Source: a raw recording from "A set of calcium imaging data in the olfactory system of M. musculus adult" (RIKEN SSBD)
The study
In vivo two-photon GCaMP imaging (Olympus FV1000) of the adult mouse olfactory system, from sensory neurons to mitral/tufted cells of the olfactory bulb. The collection compares activity during nasal airflow (natural breathing, artificial sniffing or continuous flow) and during odors at several dilutions.

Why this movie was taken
It is one trial of a series with benzaldehyde or valeraldehyde under periodic or continuous airflow. Here, inferred from labels: benzaldehyde 1:100, periodic airflow, one artificial sniff per 0.6 s. The signal is from mitral/tufted cells, probably dendrites in glomeruli; GCaMP variant not recorded. Both panels show the same 509 x 24 µm strip. Top: fluorescence (gray, lightly smoothed). Bottom: dF/F against the mean of 47-52 s (black no change, red +30%, yellow +80%, white +150% or more, blue -25%, cyan -50%), with 4 µm blur and detector offset not subtracted. 207 frames, 0.106 s apart, each the mean of 3 scans, cover 47.0-68.8 s of a 76 s recording. Stimulus times are not recorded; odor onset at about 54 s is only inferred from sampled trials. No motion or bleaching correction. The caption also fits another trial in the series.

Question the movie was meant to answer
How does calcium in mitral/tufted cells behave, in time and along the strip, during periodic airflow and around the odor presentation?

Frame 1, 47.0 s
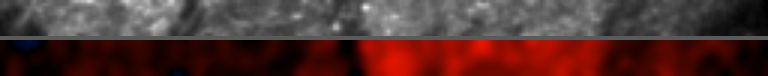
Mitral and tufted cells, the output neurons of the olfactory bulb, each send a primary dendrite into a glomerulus, where it meets axons of sensory neurons expressing one odorant receptor. Sensory glutamate, amplified by dendritic coupling and restrained by periglomerular inhibition, depolarises the tuft. Calcium then enters, probably through voltage-gated channels and NMDA receptors, and brightens GCaMP. Many sensory neurons are known also to respond to airflow pressure, so sniffing itself can drive glomeruli without odor: in rodents, about half of glomeruli receive airflow-evoked sensory input (reviewed in PMC13116878). This trial should show how that airflow rhythm, one sniff per 0.6 s, coexists with a response to what is probably benzaldehyde.

Odor is presumably still absent, yet calcium is already uneven. A stretch of about 160 µm in the middle-right of the strip stands roughly 15-27% above its own 47-52 s mean, while its neighbours are near theirs or only slightly raised. Its abrupt border coincides with a dark gap in the neuropil, as expected if dendrites in one or two glomeruli share an input their neighbours lack. Because the reference includes this moment, the excess means activity is fluctuating. It may be the peak of a sniff-locked response, spontaneous bursting or a decaying earlier event; one frame cannot tell.

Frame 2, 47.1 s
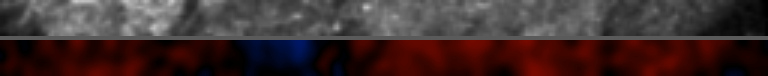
The raised middle-right stretch loses much of its excess within about 0.1 s, dropping to roughly 5-15% above its mean. If this is calcium, the dendrites there were ending a brief response: entry stops as sensory drive wanes, and pumps and buffers clear the ion. That makes a slowly decaying earlier event less likely, but a sniff-locked peak and a spontaneous burst both remain possible until the rhythm can be seen.

The tissue shifts sideways by no more than about 0.3 µm during the fall, and puncta near the gap dim in place along with the dendrites around them. Falling calcium in labelled processes therefore explains the change better than movement, although depth cannot be checked. Across the gap, a stretch about 40 µm long dips slightly below its mean while tissue on either side stays near or modestly above its own. This could be a glomerulus in a different phase, or local inhibition, but one dip could equally be noise.

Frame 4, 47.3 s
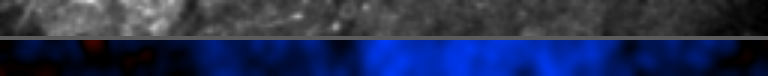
The middle-right dendrites swing from calcium excess to deficit, falling from about 10% above their mean to about 20% below it within 0.2 s. The drop extends across nearly the whole 160 µm, as expected if tufts sharing one input lose that drive together. Inhibition by periglomerular cells may hasten it, but calcium cannot show this.

Together with the opening high, peak to deficit took about 0.3 s, half the imposed 0.6 s sniff period. That favours airflow-locked activity, but a rise on schedule is still needed.

Across the gap, the dip seen earlier widens to about 90 µm and lasts, at roughly 8-10% below the mean, so noise is now unlikely. Tissue there fell about 0.1 s earlier, perhaps a different sniff phase. The dim neuropil beyond the middle-right stretch also drops, to about 8% below, whereas the far-left neuropil only returns close to its mean, so the fall is not global. Thin bright processes near the gap stand out as the neuropil around them dims, without moving sideways.

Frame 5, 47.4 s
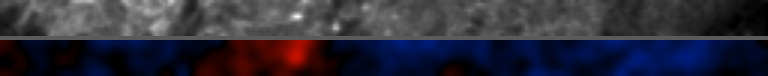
Mitral/tufted dendrites across the gap switch from calcium deficit to excess within about 0.1 s, and the middle-right ones begin to recover. Over most of its length, the stretch that was 8-10% below its mean now averages about 9% above it, reaching 20% or more at its brightest point, while the middle-right tufts climb from about 20% below to 5% below. Renewed sensory drive would explain this: glutamate depolarises the tufts, calcium enters, and GCaMP brightens faster than it usually dims.

The stretch across the gap also fell first, so its earlier rise supports a real phase difference, probably from glomerulus-specific latency to airflow. This supplies the upswing needed for airflow locking, but not yet a repeat. A 0.6 s rhythm predicts a middle-right peak near 47.6 s.

Neuropil at both ends shows no matching rise. The strongest increase surrounds a punctum that brightens in place together with the dendrites around it. In a sister trial with continuous airflow the same punctum stays steadily dim, so its flash here is probably calcium in a strongly active process rather than a focal shift.

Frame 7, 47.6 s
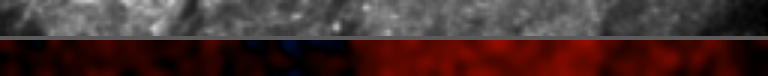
The middle-right tufts refill with calcium on the schedule predicted for airflow locking. They jump from about 5% below their mean to about 15% above it within 0.1 s, then hold near 12% across almost all 160 µm. That approaches the opening high, 0.6 s earlier. The shared rise and abrupt border suggest a common burst of sensory glutamate, probably with dendritic coupling keeping the tufts together. This weakens the idea of an isolated spontaneous burst, though one cycle is still little proof.

The dendrites across the gap, which led, are already back near their mean. The dim neuropil beyond the far edge of the middle-right stretch follows about 0.1 s late, reaching roughly 8%. This stepwise order supports staggered glomerular latencies, perhaps set by receptor type or local inhibition. Far-left tissue rises only slightly.

Breathing movement could also be periodic, but the tissue here stays in place to within about 0.3 µm while the middle-right tufts brighten broadly, favouring calcium.

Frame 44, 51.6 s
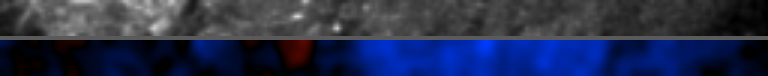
The mitral/tufted tufts are still cycling with the airflow, about seven sniffs later and presumably before odor. In the latest cycle the middle-right tufts climb from about 20% below their mean to 15% above it, then return to a similar low in about 0.6 s. That repeat matches the imposed period and the earlier swing. In a sister trial with continuous airflow the same tufts show no such rhythm, so airflow locking is now far more likely than spontaneous bursting or breathing movement. The similar amplitude suggests sensory drive has not obviously adapted. Because the mean includes the peaks, the earlier "deficit" is best read as the floor between sniffs, not evidence of inhibition.

The order also repeats: dendrites across the gap rise and fall about 0.1 s before the middle-right tufts, and one punctum there brightens again with them. Far-left neuropil is weakly modulated and later, not unresponsive. Stable latencies probably reflect differences in sensory input or local inhibition.

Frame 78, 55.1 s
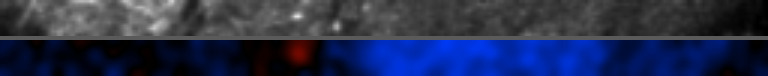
The mitral/tufted dendrites are still following the airflow, with no clear added odor response about 1 s after the inferred onset. In the latest 0.6 s cycle the middle-right tufts rise from about 22% below their reference mean to about 13% above it within 0.2 s, then fall back to about 19% below. That peak is no larger, perhaps slightly smaller, than before, though coarse sampling of each sniff could account for the difference.

The sequence is now clearer: dendrites across the gap peak first, the middle-right tufts about 0.1 s later, then the dim neuropil beyond them, and last the far-left neuropil, about 7% above its mean as its leading neighbours already drop. Such staggering argues against one rigid movement causing it all, and probably reflects glomerulus-specific input timing or inhibition.

Odor may not yet have arrived, these receptors may bind it poorly, or airflow drive may mask a weak response.

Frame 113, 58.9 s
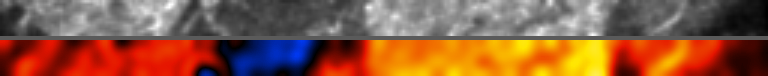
Odor has probably reached the sensory neurons, and mitral/tufted tufts along most of the strip respond abruptly. From 55.8 s, within about 0.2 s, the middle-right tufts jump from 18% below their reference mean to about 105% above and the far-left neuropil to nearly 60%, while the neuropil beyond peaks at about 125% 0.2 s later. This first burst is the largest. Later middle-right bursts reach 60-80%, still once per 0.6 s sniff, and fall back to near the mean between sniffs, a higher floor than before. Far-left neuropil stays raised, cycling between about 20% and 50%, so odor deepens its modulation as well as its tonic level.

The neuropil beyond now peaks about 0.3 s after the middle-right tufts, not 0.1 s. The middle-right tufts have kept their own phase, so the delay belongs to the neuropil beyond, perhaps because odor drive there is slower than airflow drive.

Across the gap, only the far edge is clearly excited, briefly. From the second odor sniff a core of about 40 µm stays 8-20% down, its ripple cut to about a third and no longer leading. Lateral inhibition could do this, but in other mouse work suppressed tufts nearly always also received less glutamate (PMC8059884), so odor may reduce their sensory input. A sideways jerk of 1-2 µm near 58.9 s is too brief to explain these lasting changes.

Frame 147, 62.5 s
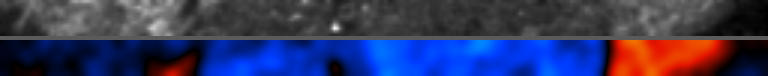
The probable odor response has ended, and most mitral/tufted tufts have gone from excitation to a quiet, lowered state. Middle-right bursts kept reaching about 75% once per sniff until 61.4 s, while far-left peaks shrank below 40%. From about 61.7 s both lose their excitation: the next middle-right burst fails, its tufts sink to 30% below their mean by 62.2 s, under even the pre-odor floor, and far-left neuropil falls just below its mean. The shared stop, about 5.9 s after the shared start, suggests odor was switched off.

The airflow rhythm is also reduced to about a quarter of its pre-odor size in the middle-right tufts and across the gap, and is weaker still far left, so the loss is widespread. The neuropil beyond is the exception: it gives one larger, longer peak of about 97% at 61.8 s, falls to 22%, and rebounds to nearly 60%. Its bursts trailed the others, so a last delayed odor volley, or release from inhibition, may drive it.

Adaptation of strongly driven sensory neurons could silence the middle-right tufts; in mice, prolonged odor reduces glomerular responses mainly at the periphery (PMC4585128). The stretch across the gap, now 20-26% down, was hardly excited, so wider inhibition or suppressed input is also plausible. Bleaching alone could not produce so abrupt a drop.

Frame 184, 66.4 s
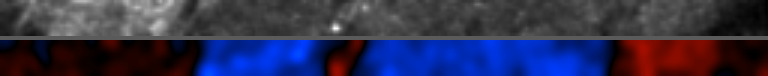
The middle-right mitral/tufted tufts are regaining their airflow rhythm sniff by sniff, so their near-silence was reversible. Their modulation grows from about a quarter to well over half of its pre-odor size. In the latest sniff they rise from 25% below their reference mean to just under it within about 0.3 s, then fall to roughly 20% below. The floor is close to its pre-odor level, but the peak misses the earlier +15%, so recovery is partial. This fits sensory neurons emerging from adaptation or depolarisation block, or fading inhibition; bleaching alone cannot explain a deficit that eases.

The neuropil beyond decays from about 60% to 15% above its mean, probably as odor drive fades. Its bumps at 62.6 and 63.2 s came within 0.1 s of the small middle-right peaks, close to the pre-odor order, so the odor-shifted timing ended with the odor response. Only a ripple of about 3% remains at the end, lowest around the middle-right peak. Far-left neuropil dips to about 10% below its mean near 63.5 s and returns to it.

Across the gap, dendrites still fall to about 20% below their mean but now rise each sniff to about 10% below, again about 0.1 s before the middle-right tufts. Their old lead has returned at reduced strength, and puncta reappear with it, as expected if they are active processes.

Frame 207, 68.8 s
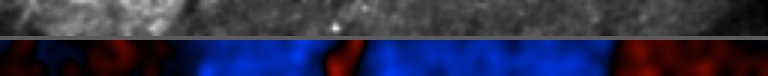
The middle-right mitral/tufted tufts have regained nearly their full pre-odor airflow swing. Their peaks climb over successive sniffs from about 3% to 14% above the reference mean; in the last sniff they rise from about 24% below to that peak within 0.2 s, then fall to 16% below. Their average still lies 7-8% under the reference, so recovery is not quite complete. Sensory drive has therefore largely returned, favouring reversible adaptation, depolarisation block or inhibition as the cause of the silence. The growing peaks also make bleaching a minor factor here.

Across the gap, dendrites again lead by about 0.1 s, with their modulation about two thirds of the pre-odor size. They reach only about their mean, with a bright punctum higher, so lingering inhibition or weaker input is probable. A slow sideways drift of about half a micrometre since the odor period may contribute to the brightness at the gap itself. Far-left neuropil is again weakly modulated and late.

The neuropil beyond the middle-right tufts has lost most of its odor excess, down to about 2-13% above its mean. Its remaining ripple of about 3% is lowest at or just after their peak and highest as they fall. This weak opposite-phase ripple may be residual odor drive or local inhibition, but it is too small to show that the odor-period timing persists.

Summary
Sensory axons release glutamate onto mitral/tufted tufts in glomeruli. The tufts depolarise, calcium enters, and GCaMP reports it. From 47.0 to 55.7 s airflow alone drove the system. The middle-right tufts cycled every 0.6 s between about -20% and +15%, dendrites across the gap led by about 0.1 s, the neuropil beyond followed by about 0.1 s, and far-left neuropil was weakly modulated and late.

At 55.8 s the probable odor response began abruptly. On the first sniff the middle-right tufts reached about 105%, far-left neuropil nearly 60% and the neuropil beyond about 125%. The middle-right tufts then burst to 60-80% once per sniff, far-left neuropil stayed raised with slowly shrinking peaks, and the core of the stretch across the gap was suppressed by 8-20%. From about 61.7 s the excitation stopped, except for a last 97% peak in the neuropil beyond. The middle-right tufts fell to -30% and the airflow rhythm almost vanished there, across the gap and far left. It recovered gradually, partly by 66.4 s and nearly fully in the middle-right tufts by 68.8 s.

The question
The movie answers most of it. Calcium follows the airflow with region-specific strength and timing: the same strip has no such rhythm before odor in a sister trial with continuous airflow, and sniff-locked sideways movement is negligible outside the gap. The probable odor adds a strong first burst, then repeated bursts, sustained elevation or suppression depending on region (55.8-61.7 s). After-effects include a widespread loss of rhythm and slow recovery. A repeat benzaldehyde trial shows the same sequence, and all four trials compared respond for about 6 s, so attribution to odor is strong but still inferred: stimulus times and a no-odor control are missing. Changes in depth cannot be excluded, the tissue jerked briefly near 58.9 s and drifted about half a micrometre, and regions are only presumed glomeruli.

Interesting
1. Airflow and odor sensitivity dissociate. Far-left neuropil follows airflow by only 4-5%, but under the probable odor it rises by some 30-40% on average with about 12% modulation. Its receptors may bind odor well yet transmit airflow weakly. Conversely, under continuous airflow the middle-right tufts keep the strong first odor burst but then show only small pulses, so their repeated large bursts seem to need airflow pulses together with odor. Sure of the pattern, not the cause. Test: compare odor-free flow rates and odor dilutions while imaging sensory axons in the same glomeruli.

2. The neuropil beyond the middle-right tufts slips from about 0.1 to 0.3 s behind them during the probable odor, while their own phase does not move. Just after odor it returns to near its old order, and only a weak opposite-phase ripple remains late in this trial; a repeat trial shows the same odor-period delay and normal timing afterwards. Odor may engage slower receptor input or change local inhibition. Fairly sure of the delay; 0.1 s sampling is coarse. Test: faster imaging over repeated trials and sniff rates.

3. The airflow rhythm nearly disappears after odor, both in the strongly excited middle-right tufts and in the suppressed stretch across the gap. Sensory adaptation or depolarisation block fits the first; the second suggests wider inhibition or reduced sensory input. In other mouse work suppressed tufts usually received less glutamate (PMC8059884). In a sister valeraldehyde trial the stretch across the gap keeps its rhythm after odor, so the effect depends on odor. Sure of the loss, unsure of the mechanism. Test: image glutamate or sensory axons together with tufts; block GABA receptors locally.

